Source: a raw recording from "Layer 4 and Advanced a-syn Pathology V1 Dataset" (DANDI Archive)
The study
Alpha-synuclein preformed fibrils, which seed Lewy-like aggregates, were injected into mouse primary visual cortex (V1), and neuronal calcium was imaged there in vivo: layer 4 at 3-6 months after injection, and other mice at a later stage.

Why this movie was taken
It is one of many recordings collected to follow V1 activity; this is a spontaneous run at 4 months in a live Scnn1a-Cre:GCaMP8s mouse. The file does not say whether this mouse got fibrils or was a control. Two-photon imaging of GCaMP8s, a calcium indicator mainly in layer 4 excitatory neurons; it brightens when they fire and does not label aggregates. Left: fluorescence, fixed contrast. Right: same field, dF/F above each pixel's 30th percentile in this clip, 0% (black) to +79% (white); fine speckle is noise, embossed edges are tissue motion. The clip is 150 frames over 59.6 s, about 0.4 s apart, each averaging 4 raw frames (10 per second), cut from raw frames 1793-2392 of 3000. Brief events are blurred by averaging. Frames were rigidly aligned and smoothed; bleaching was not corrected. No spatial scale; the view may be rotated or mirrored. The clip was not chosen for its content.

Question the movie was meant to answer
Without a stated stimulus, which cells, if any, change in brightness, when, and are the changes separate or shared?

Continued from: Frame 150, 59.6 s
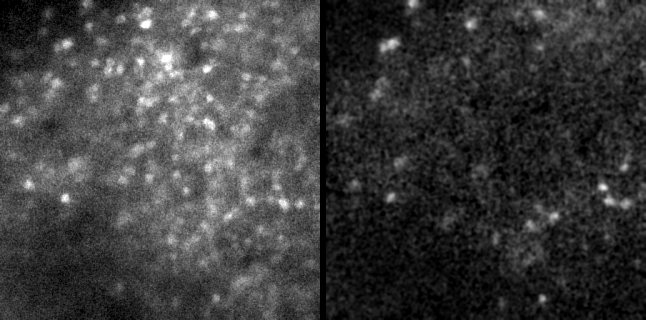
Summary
Layer 4 excitatory neurons receive thalamic input and excite one another. Their spikes admit calcium, which brightens GCaMP8s quickly and fades more slowly. Over the minute, activity was sparse and kept changing hands. A group near the top fired at 4.0-4.4 s, and another toward the upper left at 6.8 s. Two neighbours below the centre jumped together at 14.0 s but diverged by 14.8 s. Five scattered neurons switched on together at 17.2-17.6 s; three stayed active to about 26 s, and most active cells had faded by 28.0-29.2 s. A patch above the centre fired in stagger around 35.6 s, and a neuron to its right stayed largely active from 40.0 to 54.4 s. New neurons, including a right-edge cluster, were bright at 59.6 s. Three different lower-right neurons took turns: one to about 18 s, one near 20-33 s and again 53-58 s, and a third near 28-40 s. Neuropil signal swung repeatedly from about 12% below to 14% above its median. Lateral movement does not track these swings, and the resting somata keep their pattern through them, so tissue movement is an unlikely cause. Their patchiness points to real neuropil activity, though a uniform brightness change may contribute.

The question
The movie answers this largely. Dozens of somata changed brightness, mostly separately or in small groups. The clearest separate changes are the central pair diverging at 14.0-14.8 s, different active sets at 10.8, 25.6, 44.8 and 59.6 s, and two cells near the left edge firing on separate schedules near 51-52 s. Sharing is limited but real: several cells rose within about one sample at 4.4, 6.8, 17.2 and 44.8-45.2 s, and onsets cluster more than shuffled timing predicts. New firing also began nearly three times as often in samples with high neuropil signal as in those with low signal, even when each soma was compared with its own surroundings. Active somata then outlasted the neuropil, which made the two look unrelated. In anaesthetised mouse somatosensory cortex, neuropil calcium tracks the local field potential [PMC9950142], so these swings may mark shared synaptic drive. The 0.4 s sampling cannot order cells within a group or count spikes. Fibril seeding raised spontaneous activity and synchrony in layer 2/3 elsewhere [PMC8643497], but this mouse's treatment is unknown, so the movie cannot show whether fibrils matter.

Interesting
1. A scattered set may be recruited as a unit. The neuron left of the central pair, one above the centre and three lower cells started together at 17.2-17.6 s with similar time courses, and three of them started together again near 50.0 s. Common input or recurrent connections could explain this. Confidence is moderate, because the set was picked out after the fact. Testing it for co-activation in the other recordings of this mouse would help.

2. Some neurons are re-recruited or stay active far longer than most. The bottom-edge soma is bright at 10.4, 14.0, 47.2 and 58.8 s, the lower-right one at 25.6 and 54.8 s, and the neuron right of the upper patch for about 14 s with dips. The left-side cells at 25.6 and 52 s look like two adjacent somata, not one. Repeated bursting, increased excitability or slow clearance could contribute; targeted electrical recording would separate these.

3. Neighbours sometimes start together but stop separately, as the central pair did. Shared input with different intrinsic excitability or inhibition could explain this. Confidence is low: over the whole minute, nearby cells were no more correlated than distant ones. Faster imaging over longer runs, then thalamic silencing, would test it.

